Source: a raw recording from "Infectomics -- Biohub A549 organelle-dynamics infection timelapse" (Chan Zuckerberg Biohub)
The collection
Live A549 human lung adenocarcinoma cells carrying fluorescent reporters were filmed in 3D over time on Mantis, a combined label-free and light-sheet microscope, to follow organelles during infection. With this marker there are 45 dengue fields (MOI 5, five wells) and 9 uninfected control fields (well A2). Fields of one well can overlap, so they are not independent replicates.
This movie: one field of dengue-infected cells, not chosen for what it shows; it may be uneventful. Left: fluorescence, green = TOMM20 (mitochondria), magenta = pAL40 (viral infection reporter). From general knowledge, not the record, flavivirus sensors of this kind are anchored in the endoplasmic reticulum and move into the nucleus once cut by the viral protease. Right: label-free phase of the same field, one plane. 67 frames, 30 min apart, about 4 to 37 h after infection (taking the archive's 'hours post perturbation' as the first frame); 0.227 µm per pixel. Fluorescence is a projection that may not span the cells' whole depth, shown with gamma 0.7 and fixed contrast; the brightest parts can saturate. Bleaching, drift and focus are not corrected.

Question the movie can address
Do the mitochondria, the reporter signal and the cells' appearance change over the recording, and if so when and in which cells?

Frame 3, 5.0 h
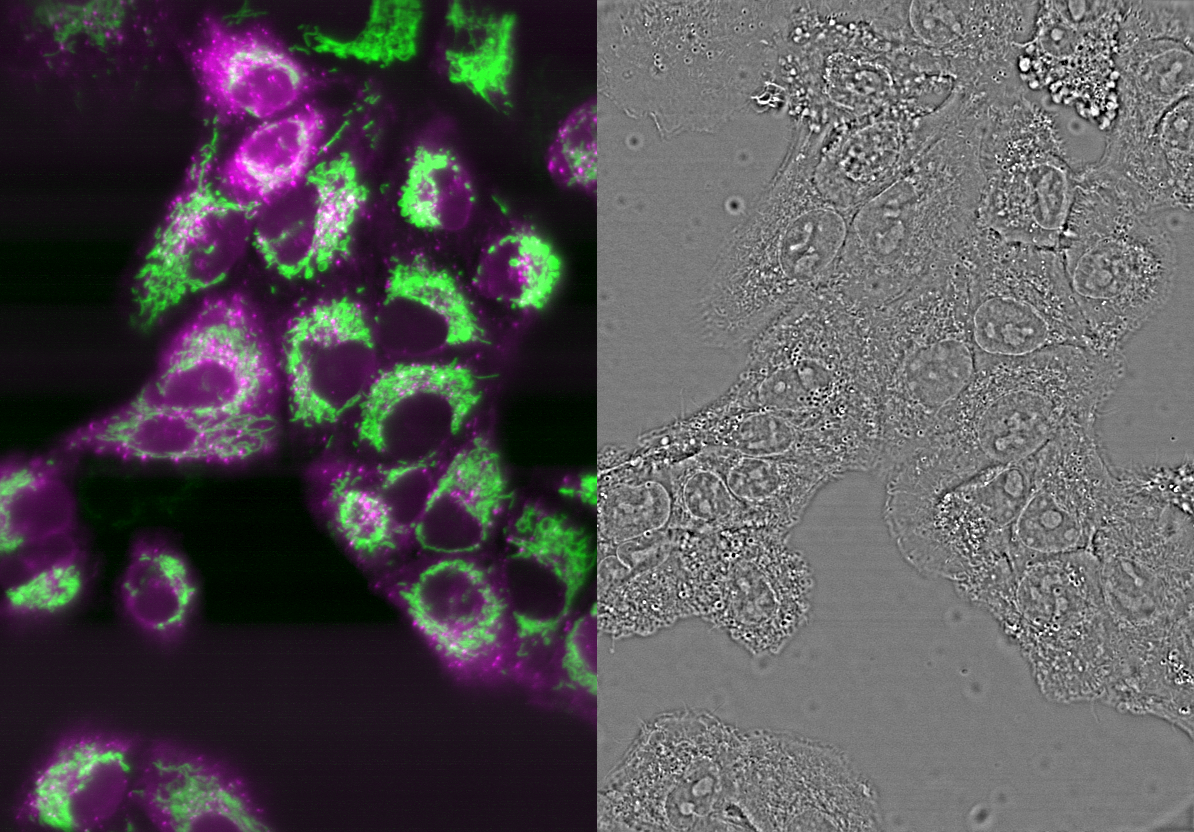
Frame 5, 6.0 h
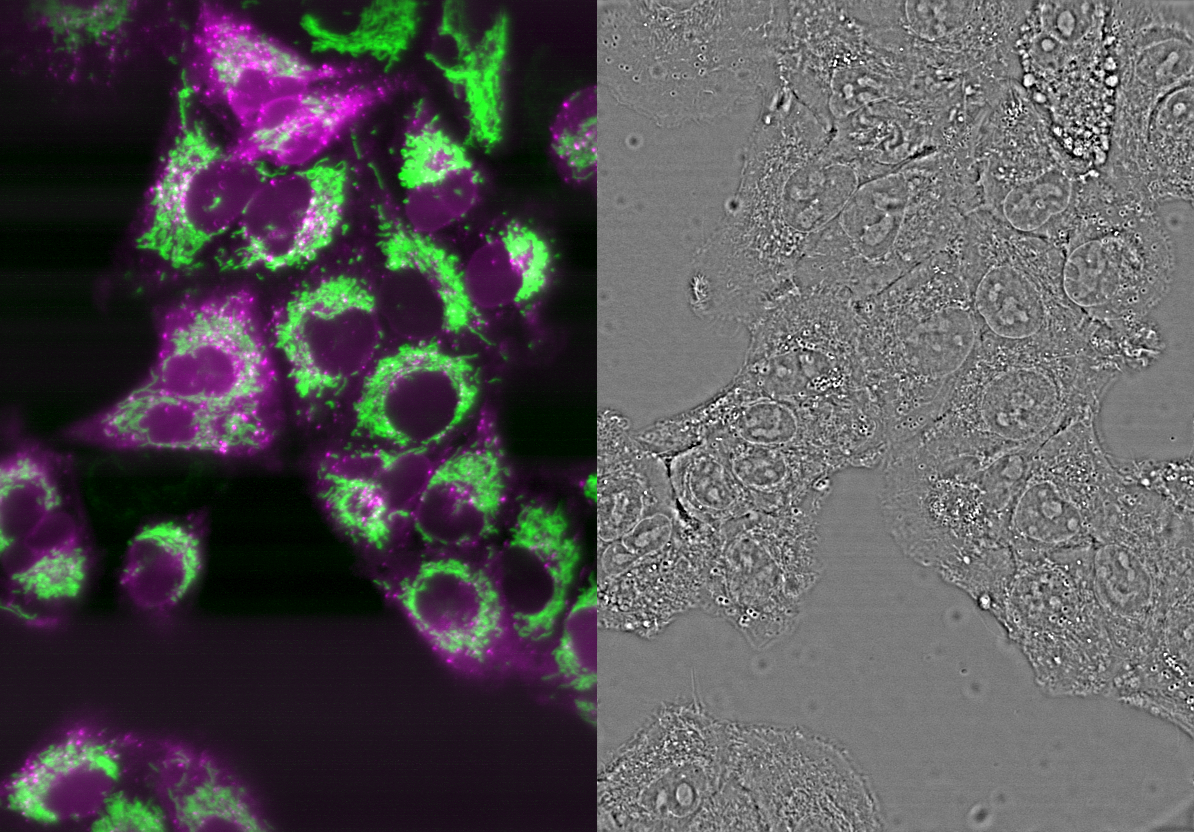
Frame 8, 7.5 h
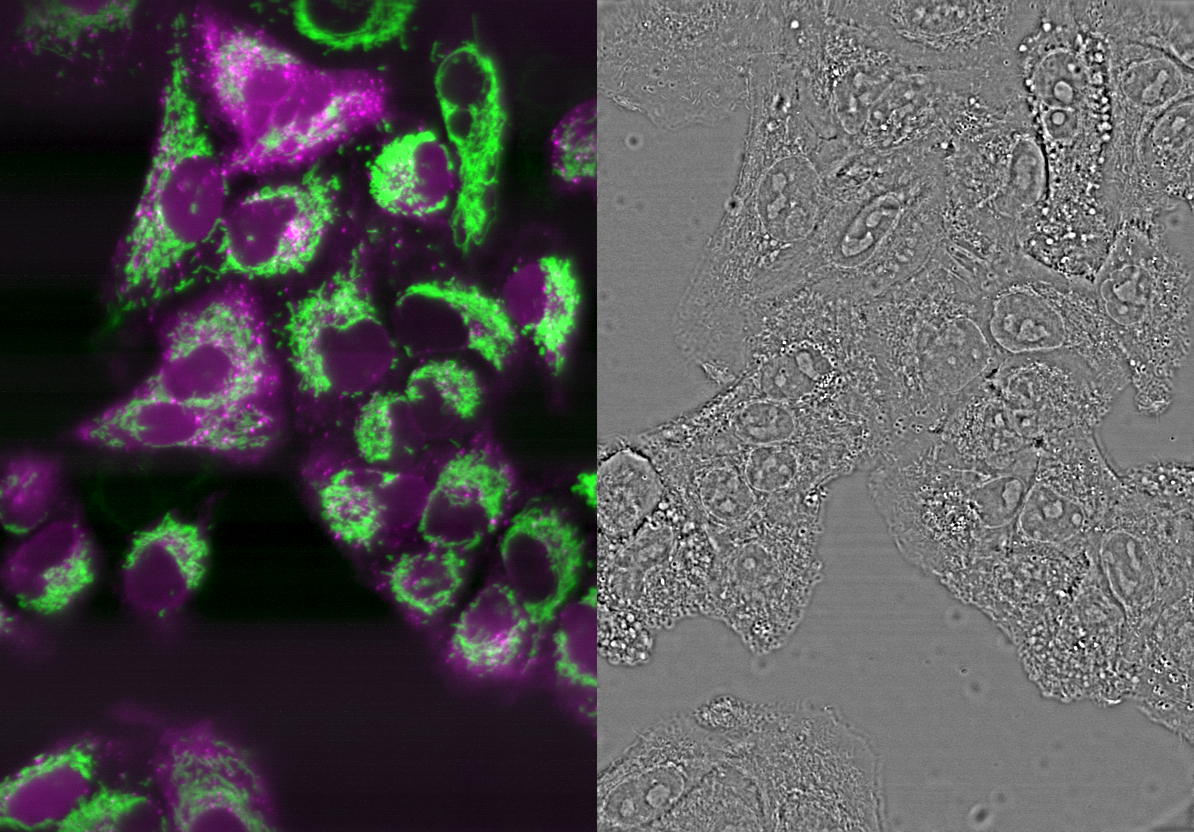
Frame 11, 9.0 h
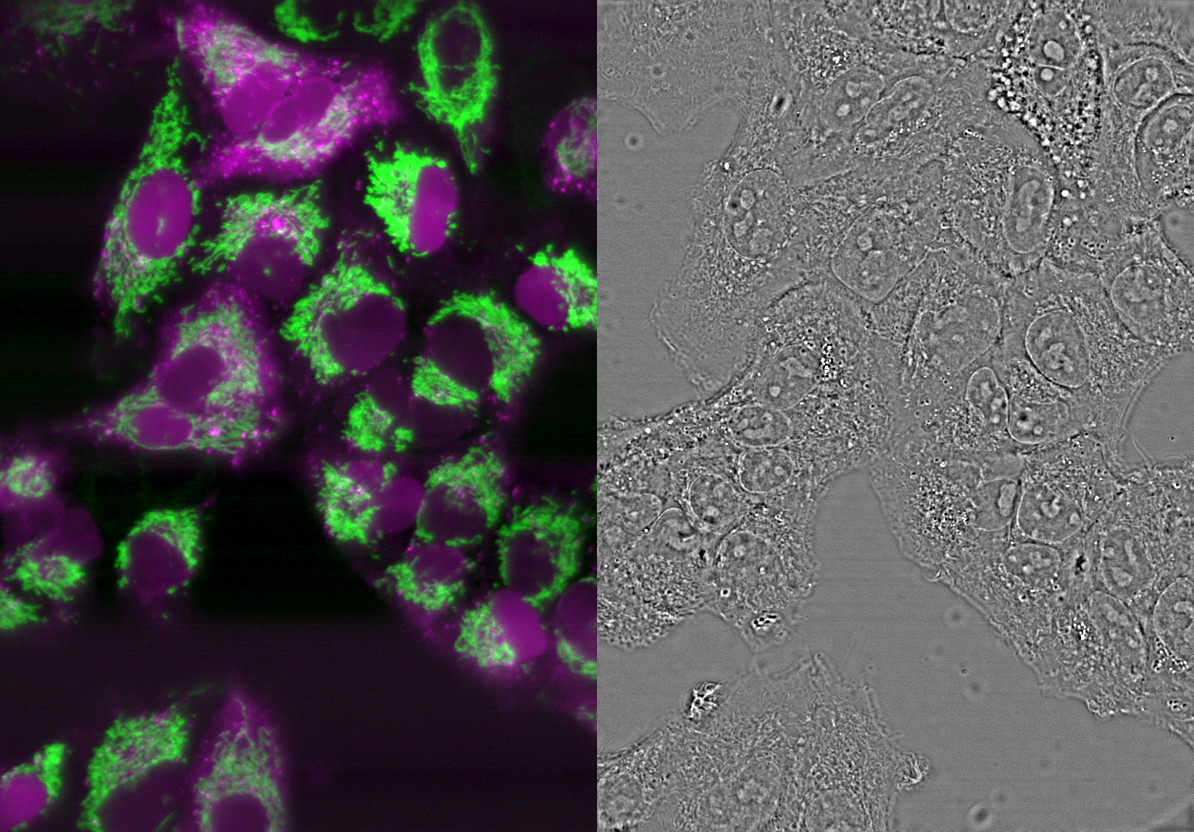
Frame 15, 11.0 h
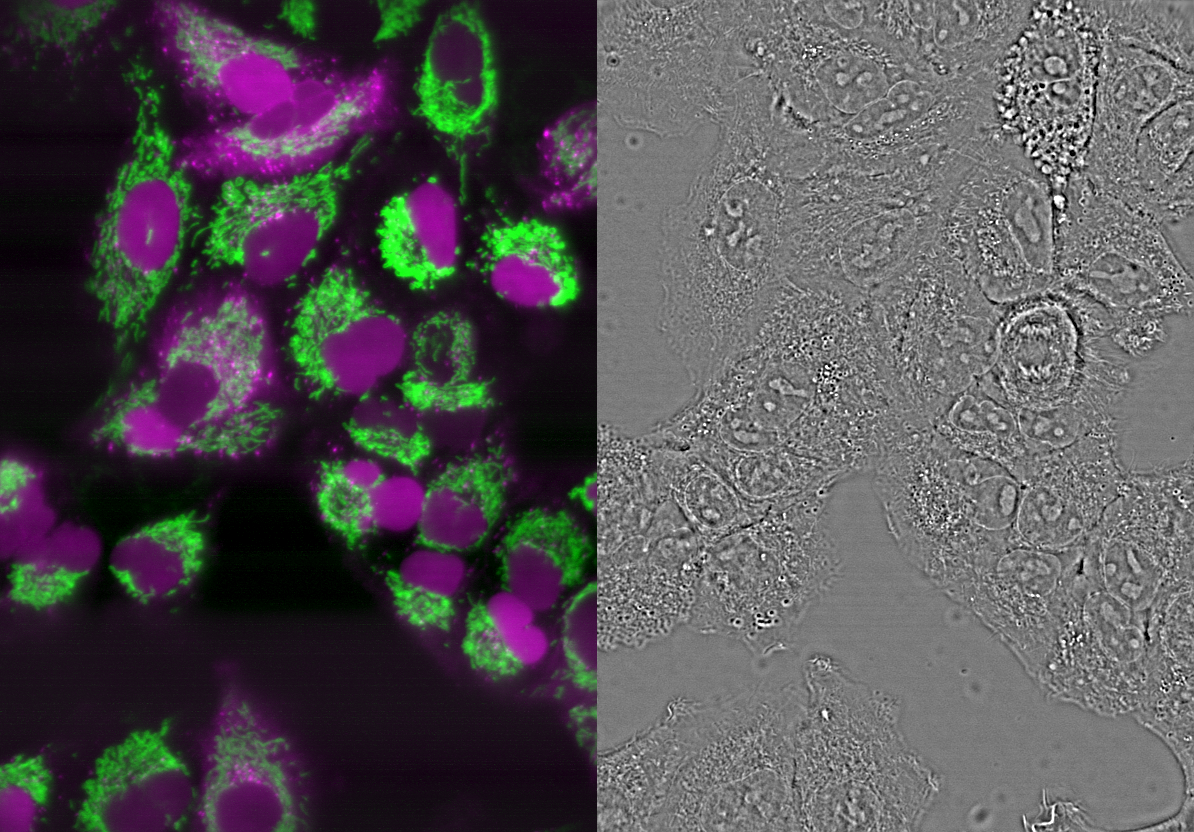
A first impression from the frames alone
Sister cells that share a reporter inheritance move it into the nucleus about 4-5 h apart. The brightest cell divides at 4.5 h, and the touching pair that stays in place appears to be its daughters. The upper sister has a clearly bright nucleus by about 11 h. The lower sister still holds hazy cytoplasmic reporter around a dimmer nucleus at 12-14 h and catches up only by about 16 h. Sisters start with similar reporter, cell-cycle phase and inoculum exposure, so expression level and cell-cycle stage are poor explanations. Unequal partition of entering virus or a stochastic start of replication is possible (inference). The notes describe both nuclei but do not treat them as a sister comparison.

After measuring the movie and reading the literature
Infected sister cells switch three hours apart
In one of six sister-cell pairs that could be timed in dengue-infected cultures, an infection sensor moved into the nucleus about three hours later in one sister than in the other, although both started with similar amounts of it; why is untested.

First, what could not be tested: no viral RNA or protein is imaged, the fluorescence is a projection, and no control sister pair was tracked. The cause of the delay below is therefore unknown.

The reporter is thought to sit on the endoplasmic reticulum and to release a nuclear-bound fluorescent protein once the dengue protease cuts it. The question is whether two daughters of one cell release it at different times. In this pair they do. The brightest cell divides between frames 1 and 2, and its daughters stay touching. They hold similar reporter: 8% apart at frame 3, though 26% apart the other way when rounded at frame 2. The upper nucleus brightens from about 10 h as its cytoplasm empties. The lower one starts near 13.5 h. The delay is 3.05-3.6 h by nuclear brightness, 2.15-3.5 h by ratio and 1.95-3.3 h by cytoplasmic loss. It is about 3 h, less than the 4-5 h first written, and it shortens late, so it is not a simple time shift.

Could the processing make it? Saturation affects the ratio-8 crossing, the shift fits and the half-rise, but not the nuclear-level crossings. The nuclei partly overlap in projection; cytoplasm away from the overlap gives the same order, which makes a depth effect unlikely but not excluded.

The large lag is 1 of 6 timed pairs, and it was chosen because it stood out. The other five, one in this field and four in three other dengue movies, differ by 0.14-1.6 h. In the one uninfected movie opened, bright cells show no bright nuclei to frame 60.

Similar inheritance and shared birth weaken expression level and cell-cycle stage as causes. They do not choose among uneven sharing of virus, a chance start after division, or separate later entry. Slow import is another candidate, because the lower nucleus looked like two pieces for about an hour after mitosis.

The record says nothing on this. The nearest paper opened, PMC9640912, uses a similar dengue sensor and finds movement from about 8 h and none in mock cells; a word search there found no sister comparison. Variable infection start is described for other viruses. I found no sister-pair timing in dengue, with a small number of searches. What is left as new is one pair, a single example of known variation. Whether sisters are usually closer than neighbours would be more informative, but my neighbour figures are unvalidated and cannot settle it.

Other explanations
1) Nuclear import or envelope difference: about 15%. The lower sister's nucleus looked like two pieces at about 6-7 h and one by 8.5 h, which could slow import. Against: similar N/C at 7 h; its cytoplasm stayed speckled as if uncut (by eye, not measured).
2) Depth, overlap or focus in the projection: about 7%. The nuclei partly overlap for several hours. Against: cytoplasm away from the overlap gives the same order; the dark lower nucleus is visible as such. Not excluded without the volume.
3) Unequal reporter inheritance: about 4%. The frame 2 sums differ by 26%. Against: 8% at frame 3, and a pure scale difference would not shift N/C.
4) Different cell-cycle progress or growth after division: about 3%, not tested.
5) Not sisters: about 1%, contradicted by frames 1-4.

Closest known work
Nearest opened: PMC9640912, an ER-anchored protease-cut dengue reporter in U2OS cells; translocation begins about 8 h and is absent in mock. Same kind of sensor and similar onset; a search for 'sister', 'daughter', 'mitosis', 'variab' and 'asynchron' found nothing. Left as new: only one timed sister pair with a lag near 3 h, and five closer ones.
PMC11347022 (opened passages): single-cell vaccinia compared with poliovirus; start time varies between cells and depends on dose; cell state and stochastic starts are discussed. No sister comparison in the passages.
PMC8402812 (opened passages): review of single-cell infection variability including dengue; no sister pairs in the passages returned.
PMC12197577 (opened passages): review of Flaviviridae live imaging; protease reporters give single-cell resolution.
Not opened, abstracts only: PMC6146703, adenovirus genomes on mitotic chromatin, shared equally; PMC6418128, correlated transcription in sister cells, not infection; PMC8100109, stochastic poliovirus model.

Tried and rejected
Against my reading: the lag is absent in 5 of 6 pairs; late cytoplasmic and high-N/C thresholds give only about 2 h; frame 2 sums differ by 26%; the lower nucleus was irregular after mitosis.
Automatic backward tracking: median half-rise 13-17.5 h per field; median neighbour differences 1.5-3.8 h, with 19-50% of neighbour pairs at 4 h or more, so a 3 h lag is not unusual for neighbours. Not validated by eye, may jump between nuclei, includes dividing cells and uses a different timing rule: context only.
Pairs dropped: other4 F (already nuclear, two points missed), other4 E and main P3 (identities ambiguous), other3 C (one sister leaves the field). Later divisions and one ambiguous early pair in other2 were not timed. Pair D lost one misplaced point.
A second touching pair in the main movie also switches hours apart (about 10-11 h against 15-16 h by eye), but was born before filming; kinship unknown.
Not run (tool calls used up): repeat ROI placement, control sister tracking, validated neighbour comparison.

